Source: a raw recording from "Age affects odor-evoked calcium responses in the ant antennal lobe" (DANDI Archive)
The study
The authors image odour-evoked calcium in the antennal lobe of living clonal raider ants (Ooceraea biroi) and ask whether odour coding differs between young, nurse-like workers (about two weeks old) and older, forager-like workers (about two months old). Ants receive five general odorants and two alarm pheromones at 3% or 48% in paraffin oil, or the oil alone.

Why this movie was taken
It is one of many recordings in that set, not chosen for what it shows. A 15-day-old worker gets 3% isopropanol, a general odorant, triggered from 2.4 to 7.4 s. GCaMP6s in Orco-positive olfactory sensory neurons reports calcium in their axons in the glomeruli. Right lobe, two-photon; up is lateral, right is anterior, but the picture may be rotated or mirrored. Top row: mean of 4 planes 25-70 µm deep; bottom row: mean of 4 planes 85-130 µm deep, with separate intensity contrast. Left: fluorescence; right: dF/F against the first 3 volumes (dark grey none, brighter a rise, black a fall). 40 volumes, 1.21 s apart, 0-47.18 s; 0.385 µm per pixel. Only 8 of 33 planes are used, so some glomeruli are missed. Planes are aligned in x and y only: depth shifts can cause flicker or lobe-wide mottling, and bleaching slow dimming.

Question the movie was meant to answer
Does calcium in the glomeruli change around this odour pulse, and if so where, when and in which direction?

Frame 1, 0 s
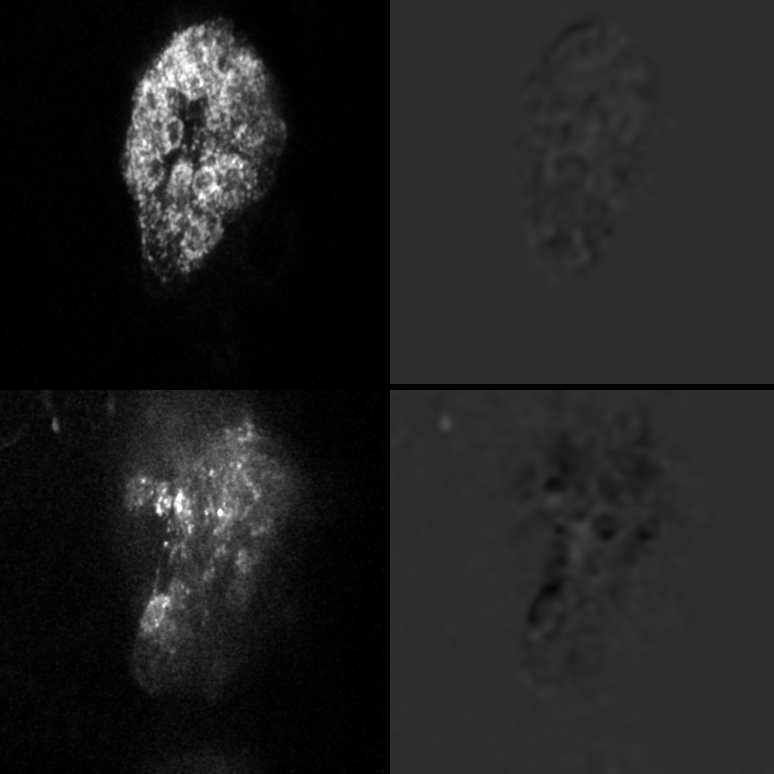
The right antennal lobe is at rest, with its sensory axons at baseline calcium before isopropanol is triggered. Olfactory sensory neurons in the antenna send axons here. In insects studied so far, neurons sharing a receptor generally converge on one glomerulus, where they excite projection neurons and local interneurons; clonal raider ants have about 500 glomeruli. Orco is the co-receptor that odorant receptors need to form working ion channels. An odour that opens them makes the neurons fire, and calcium entering their terminals brightens GCaMP6s, so the movie reports sensory input to the lobe, not its output.

In the shallow slab, labelled terminals pack the lobe into closely fitted glomeruli, several of them rimmed with a dimmer centre, as expected if sensory axons end mainly in the glomerular cortex. The dark central gap is probably unlabelled neurites or tracts. Deeper, labelling is sparser, with bright puncta, strands that may be axon bundles, and a distinct glomerulus at the medial end.

The dF/F is nearly flat in the shallow slab. The deep dark patches, some paired with lighter ones, fit a small depth shift better than inhibition, since this volume belongs to its own baseline. The test is whether 3% isopropanol recruits a few glomeruli, many or none.

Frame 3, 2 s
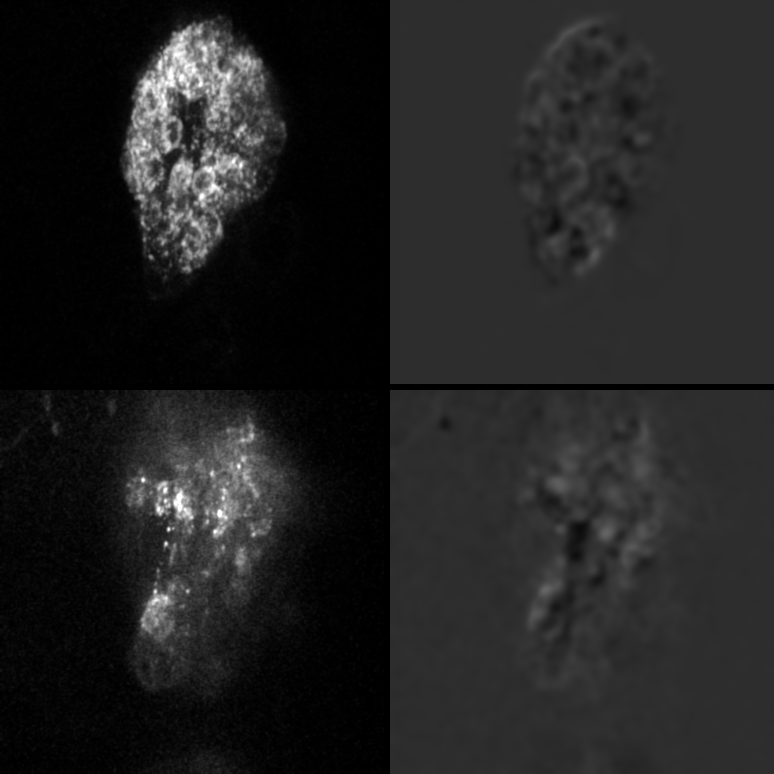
The sensory axons still show no odour response. This volume falls just at the trigger, and vapour has yet to reach the antenna, open receptors and drive calcium into the terminals, so the lobe is probably still reporting resting input.

What changed is which tissue is in view. In the deep slab the medial glomerulus looks rounder, a faint rim has appeared beside it, and puncta along the central strands have rearranged. Its margin, dark in dF/F at 0 and 1 s, is now light, while the strands have gone the other way. Shallow glomeruli show thin light rims next to dark patches, and the lobe's lateral edge carries a light line. Such paired, edge-following changes fit the brain moving slightly in depth, perhaps with the ant's own movements, better than whole glomeruli being excited or inhibited.

This volume is also the last of the three averaged as baseline, so its light patches partly mirror the earlier dark ones. A real response should fill a glomerulus and outlast this flicker.

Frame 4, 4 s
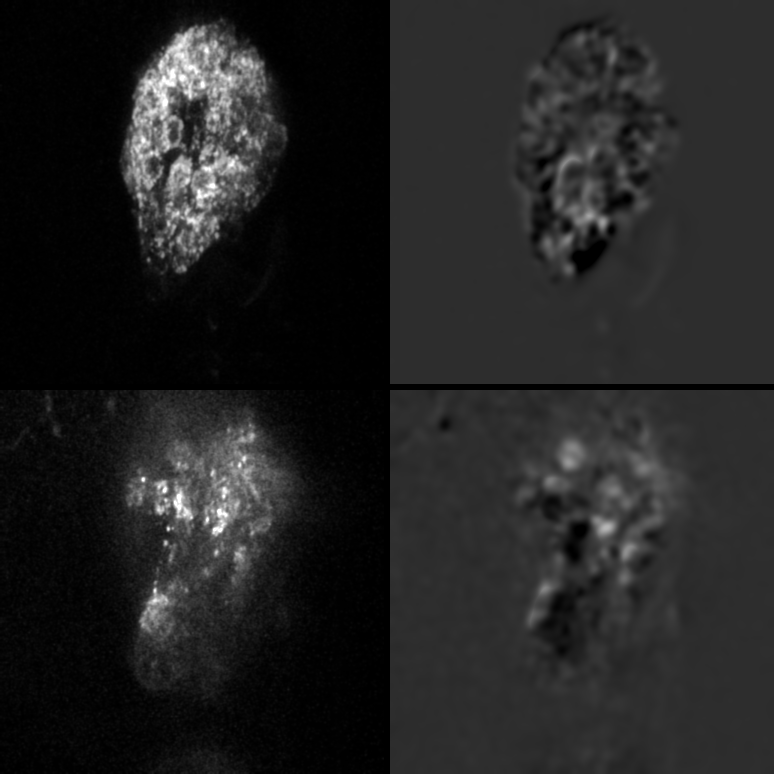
The brain has moved further in depth about a second into the pulse, so no odour response can yet be separated from it. In the shallow slab the lobe's anterior-medial bulge has dropped out, leaving a solid black patch in dF/F, while the ring-shaped glomerulus nearby has lost its crisp rim and a faint arc has appeared in the tissue beyond. Odour-driven calcium cannot redraw the lobe's outline, so that black patch is tissue leaving the slab, not inhibited axons.

The best candidate for a response is deep and lateral, where a round, glomerulus-sized patch has lit up and is now faintly visible in fluorescence too. Its timing would suit receptor neurons firing to isopropanol and loading their terminals with calcium. But that spot was already slightly light at the trigger, and its neighbours have strengthened along the same earlier pattern, so a glomerulus sliding into view is at least as likely. Fading after the odour ends, without the outline shifting back, would favour calcium.

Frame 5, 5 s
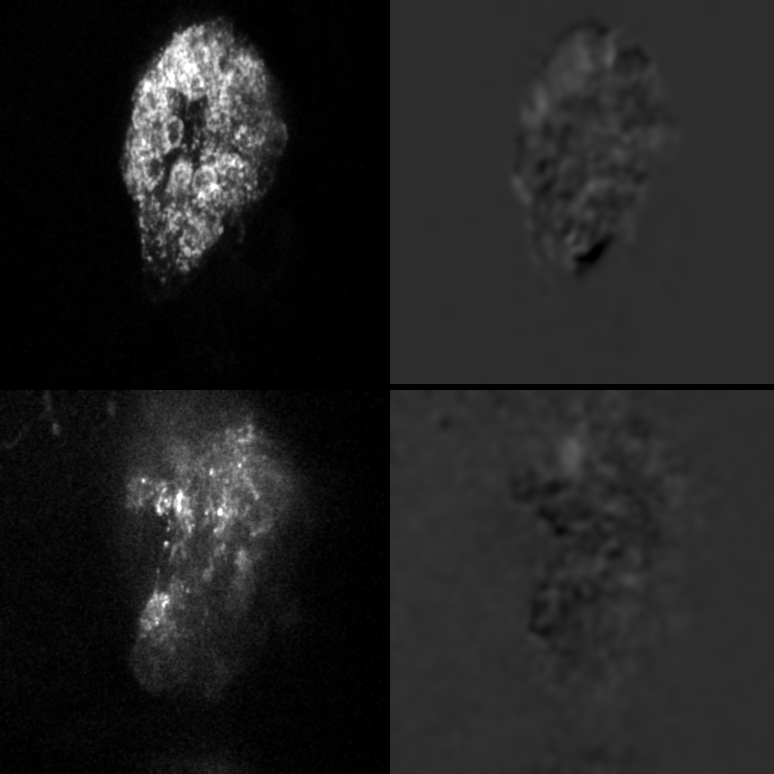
The brain has largely settled back to its baseline depth while isopropanol is still on, and sensory axons in the lateral part of the shallow lobe are probably weakly active. Their terminals have brightened broadly, by about 10% across the lateral-posterior glomeruli and nearly 20% in the strongest patch, without their outlines being redrawn. Receptor neurons firing to isopropanol would do this some two seconds into the pulse, and a second isopropanol trial in this ant brightens the same region at the same time. The rise is small and the rest of the lobe is slightly lighter too, so some residual motion is possible.

Most of the other apparent activity has gone with the displacement. The black anterior-medial patch has shrunk to a crescent, the faint arc beyond the lobe has vanished, and the deep strands and medial glomerulus have lost their strong light-dark pairs.

The deep lateral candidate from 4 s has faded by more than half to a weak, elongated smudge. Because this drop came mid-pulse and along with the outline's return, a glomerulus sliding through the slab probably caused much of that brightening; receptor neurons adapting quickly are less likely but possible.

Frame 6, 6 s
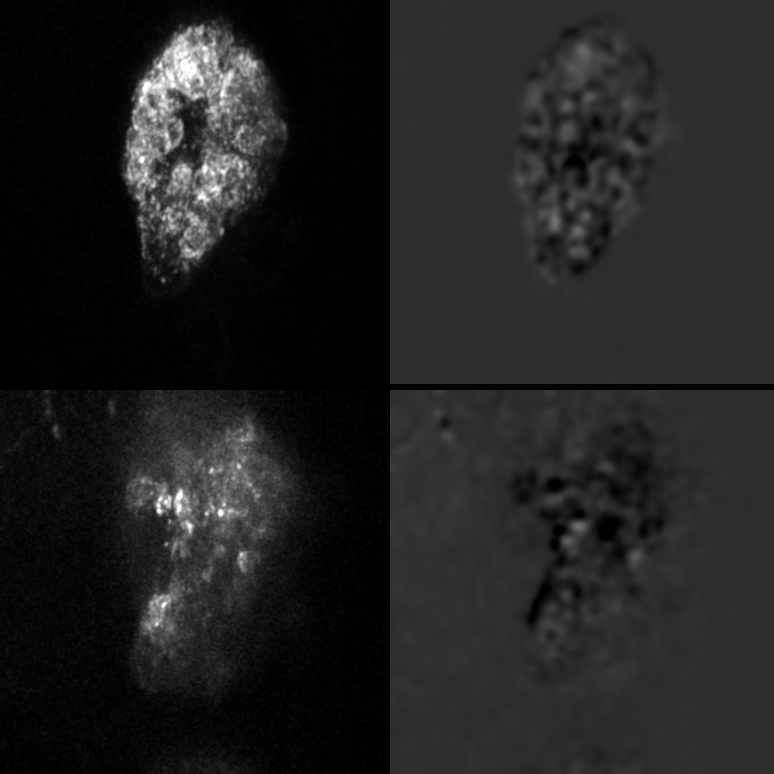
The brain has moved again, apparently in a different way from 4 s, while isopropanol is still on, and the weak lateral rise in the shallow sensory axons persists. Averaged over the region that brightened at 5 s, the terminals remain nearly 10% above baseline, strongest toward the lateral end, although the posterior part has broken into mottling. Lasting through a change of depth favours calcium entering active terminals, but new structure in the slab could account for some of it.

Elsewhere the changes look like motion. In the deep slab, small light and dark spots now sit side by side along the strands, and a black strip follows the posterior edge of the medial glomerulus. A punctum and thin process well outside the lobe have shifted too, which odour-driven calcium could not explain. In the shallow slab, several glomeruli show crisper outlines and the anterior-medial crescent has broken up.

The deep lateral candidate has nearly vanished during the pulse, so it fails the persistence test, although this new movement could also hide a weak response. Isopropanol at 3% probably activates some lateral receptor neurons only weakly.

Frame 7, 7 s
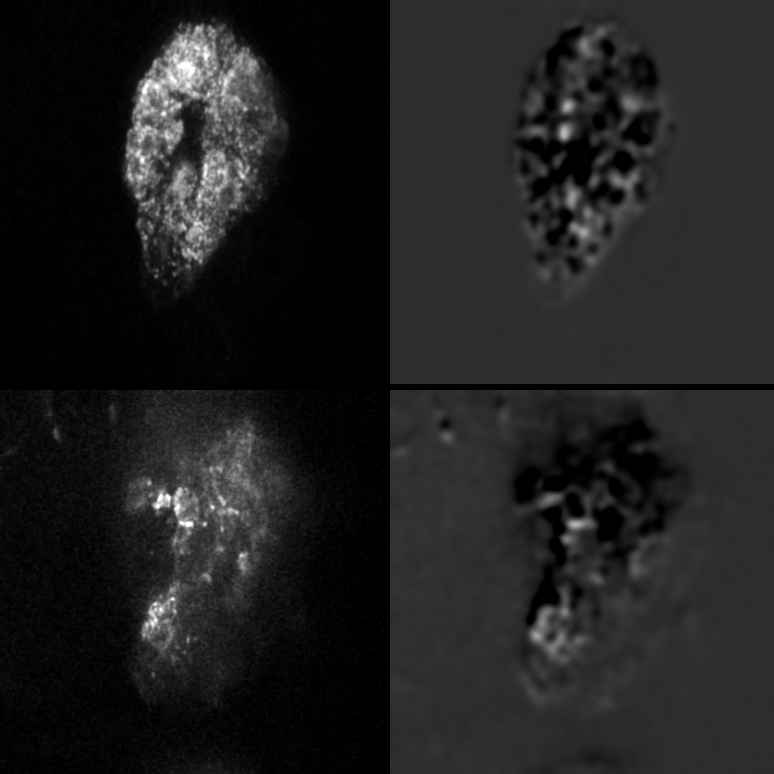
The brain makes its largest displacement so far as the isopropanol pulse ends, so the weak lateral rise can no longer be followed and no other sensory-axon signal can be separated from the motion. In the shallow slab, the glomeruli seen at 6 s have been replaced by different ones: the ring beside the central gap has lost its shape, the gap now runs farther medially, and dF/F has broken into light and black patches finer than most glomeruli. In the deep slab, the lateral half has darkened broadly while its haze has thinned and fine processes have appeared. That fits a different depth better than widespread inhibition of receptor neurons, and puncta outside the lobe have shifted as well.

The deep medial glomerulus is the new candidate, because much of it has lightened. But its posterior and lateral border is black, and its interior has been redrawn into sharp puncta, so it has probably moved within the slab. Calcium would be favoured only if the rise persists once the old outlines return.

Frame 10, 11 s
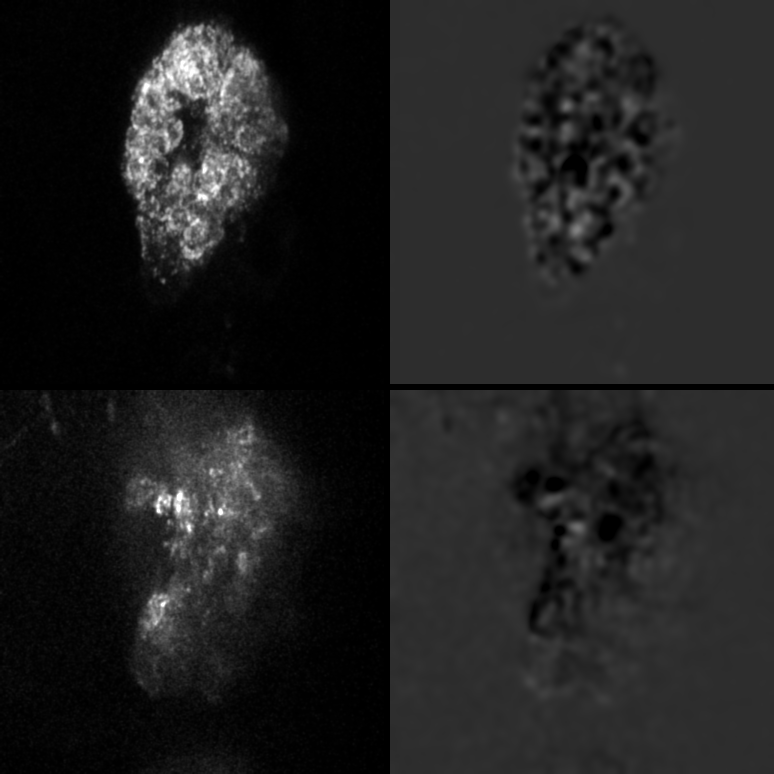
The ant's brain stayed displaced for about three seconds after the isopropanol pulse, then moved most of the way back within one volume, and the weak lateral rise in the shallow sensory axons has gone. The lobe at 11 s lies close to its depth at 6 s, yet its lateral terminals are now about 10% dimmer than then, against about 4% medially. Calcium clearing after the odour would leave this difference, so it supports a small lateral response, although the two positions are not identical.

The medial candidate does not gain such support. From 7 to 10 s the deep medial glomerulus stayed lighter than baseline over much of its interior. By 11 s that rise is gone, just as the black lateral half recovers and the shallow ring beside the central gap regains its shape. Terminals clearing calcium should dim without redrawing neighbouring glomeruli, so this glomerulus fails the test set at 7 s. The broad deep darkening also lifted in step, further weakening inhibition as its cause.

The return is incomplete: a round deep spot and part of the shallow central gap remain black. A shallow medial glomerulus now shows a clear rim and looks light in dF/F, but dark patches flank it, so residual displacement is the likelier cause.

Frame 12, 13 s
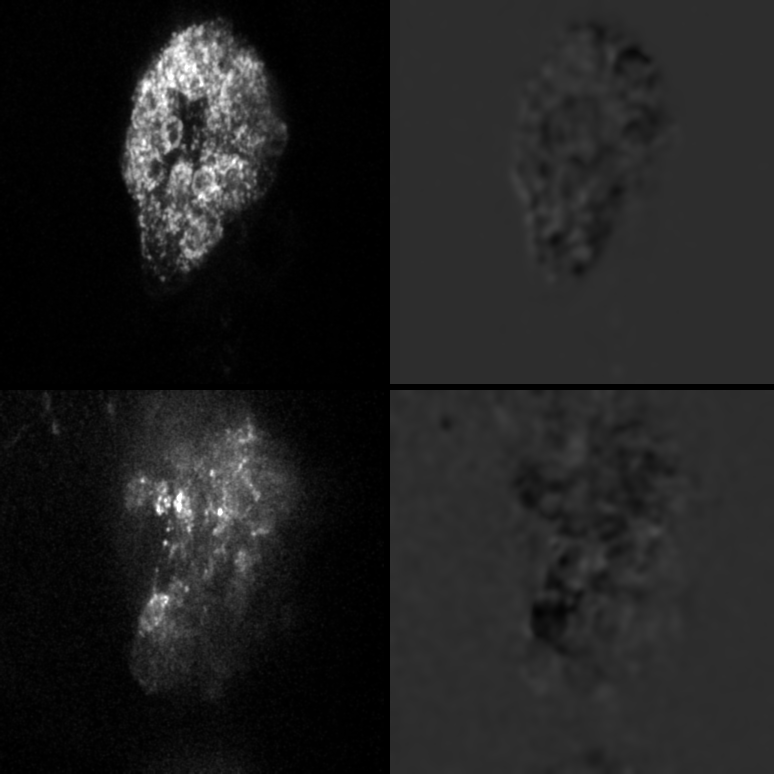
The brain has settled close to its baseline depth about five seconds after isopropanol ended, and the sensory axons show no lingering calcium rise. Most of the shallow mottling collapsed by 12 s and flattened further by 13 s, while the ring-shaped glomerulus beside the central gap regained a crisp rim. The shallow medial glomerulus that looked light at 11 s has lost both its clear rim and its lightness, so it was probably residual displacement too. The black round deep spot faded in the same step.

The deep medial glomerulus now goes the other way: its dark border at 12 s has filled in by 13 s, leaving much of it below baseline. Reduced firing after the odour could do this, but a dark crescent has also sharpened at the shallow anterior-lateral edge, so a small remaining tilt or depth offset is likelier. This calmer view argues against a sustained response; a brief one could already have decayed.

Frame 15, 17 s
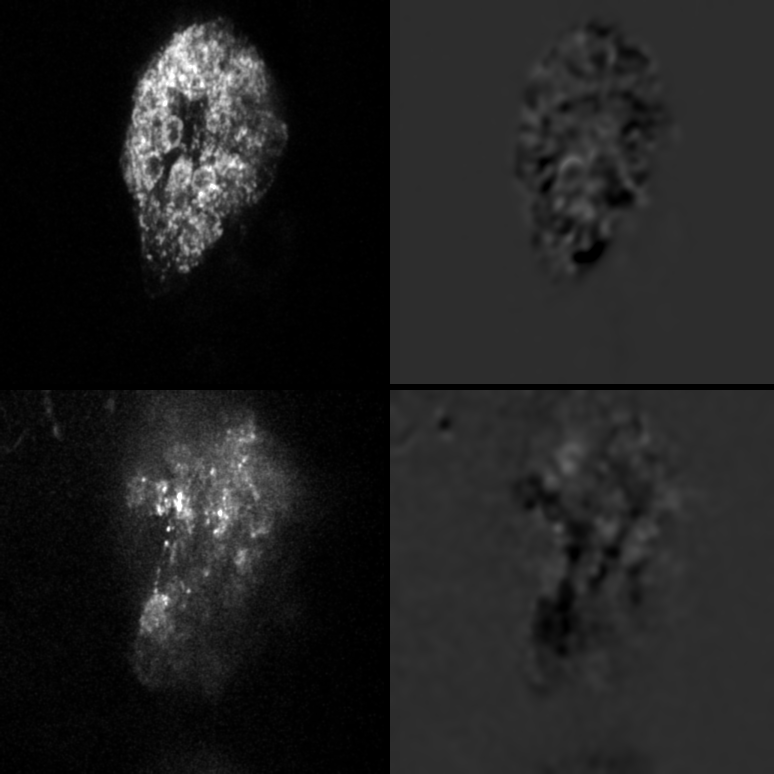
The brain holds nearly still for about three seconds, then shifts again by 17 s, roughly ten seconds after isopropanol ended. Its new position partly repeats the 4 s pattern without odour: the shallow anterior-medial bulge leaves the slab as a black crescent, fine mottling returns, and a round deep lateral patch lightens. A faint glomerulus is now visible there. The patch reaches only about half its 4 s brightness, so a glomerulus sliding into view can explain part of that candidate, but this comparison does not exclude a contribution from isopropanol-driven calcium.

At 16 s the shallow terminals were at their flattest since the trigger, so no input remained elevated there. The deep medial glomerulus stayed below baseline throughout, and the darkening now runs up into the strands. Reduced receptor-neuron firing is possible, but the dark area keeps changing shape and a punctum outside the lobe is dark again from 16 s, so a residual depth offset is likelier, perhaps with some bleaching.

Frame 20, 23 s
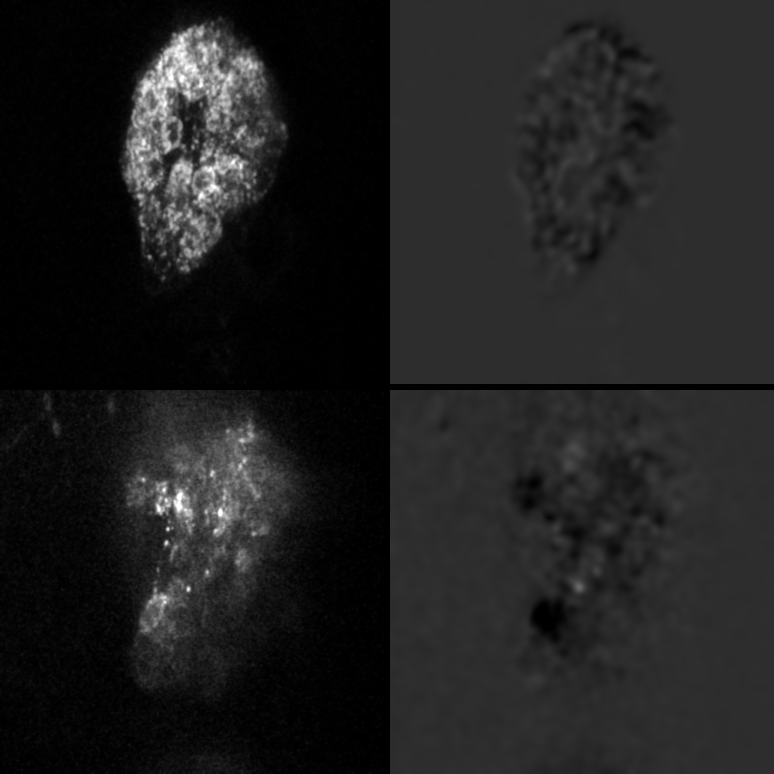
The brain swings further from its baseline depth until about 19 s, then settles over the next three seconds. The sensory axons show no delayed calcium rise in the shallow slab: the anterior-medial crescent and mottling shrink together after 19 s, leaving the terminals nearly flat. The deep lateral patch does not follow the lobe quite so closely. It dims at 19 s, brightens once more at 21 s as the lobe is already settling, then fades; with the pulse over for thirteen seconds, a glomerulus sitting near the slab's edge is still the likelier cause.

The deep medial glomerulus behaves differently. It turned solid black at 18-19 s, but while the strands recovered, its darkness shrank to a compact spot that stays strong at 23 s. Its fluorescence now shows a rim around a dimmer centre, where at 17 s it looked filled. Receptor neurons firing less after isopropanol could lower calcium there, and the spot's persistence makes this harder to dismiss. However, a slab passing through the sparsely innervated core would also expose a ring, and a second dark patch remains near the lobe's posterior edge. A small residual depth offset or tilt is still likelier.

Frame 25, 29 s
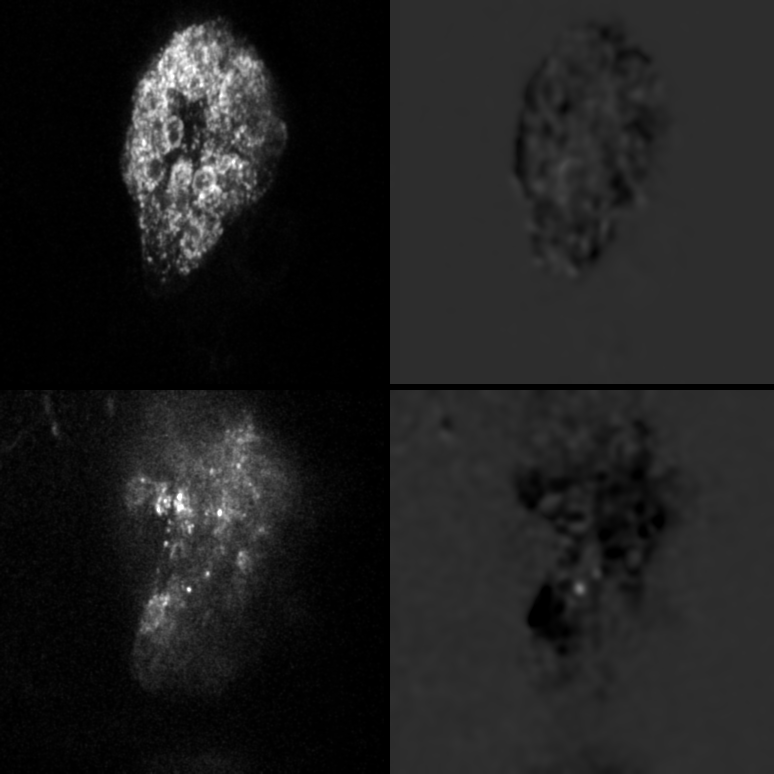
The brain holds close to baseline depth until 28 s, then shifts again by 29 s; the sensory axons show no late calcium rise. Through 28 s the shallow terminals stay nearly flat. The deep lateral patch brightens slightly to 25 s and is gone by 28 s, again behaving like a glomerulus drifting through the slab rather than a response eighteen seconds after isopropanol ended.

At 29 s the deep anterior-lateral region darkens within one volume, while a black line appears along the shallow posterior edge and a thin process outside the lobe changes shape. Such coordinated changes fit movement better than many receptor neurons falling silent together.

The deep medial glomerulus stays below baseline throughout, but its dark area swells and shrinks between volumes, and a small light punctum persists beside it. This pairing favours a lasting depth offset, perhaps with bleaching, although lower resting calcium in those axons remains possible.

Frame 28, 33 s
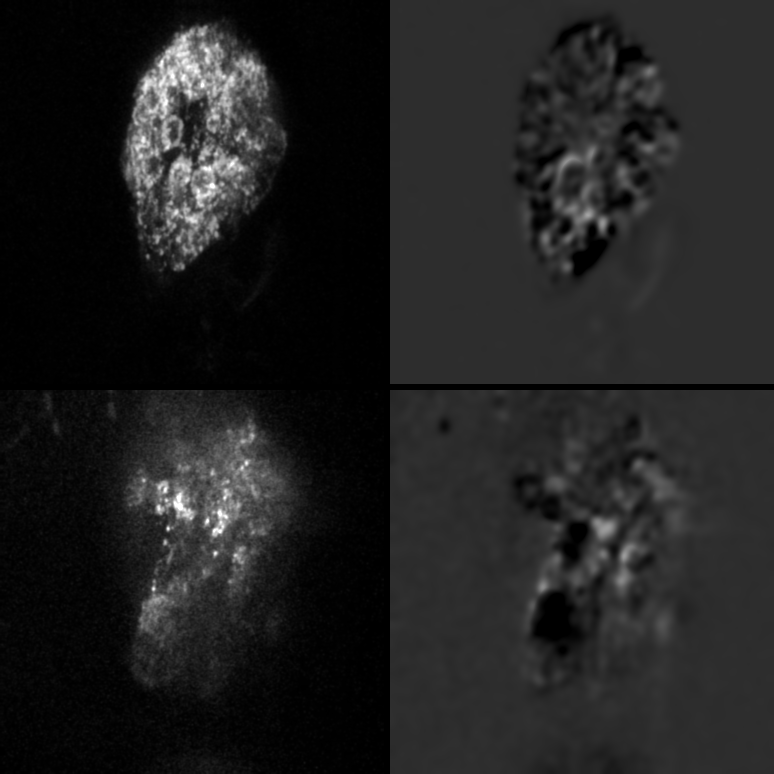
The brain settles toward its baseline depth until 31 s, then jumps within one volume about 25 s after isopropanol ended. As it settles, the shallow terminals stay nearly flat and the deep anterior-lateral darkening eases, so that darkening was not a lasting drop in input.

By 33 s the shallow anterior-medial bulge has turned black, mottling has returned, and the faint arc beyond the lobe is back. The pairing of lost bulge and arc, first seen at 4 s, now recurs without odour, so motion caused those changes then. The deep lateral patch, however, barely lightens this time, although the shallow lobe lies close to its 4 s position. Its brightening at 4 s is therefore not fully reproduced by motion, and a small response there remains possible. Deep light patches appear beside black ones along the strands as puncta rearrange, so tissue sliding through the slab is likelier than spontaneous axon firing.

The deep medial glomerulus stays black across both positions, while the light punctum beside it disappears at 33 s. Bleaching or lower resting calcium remains possible there, though its new light rim shows movement contributes.

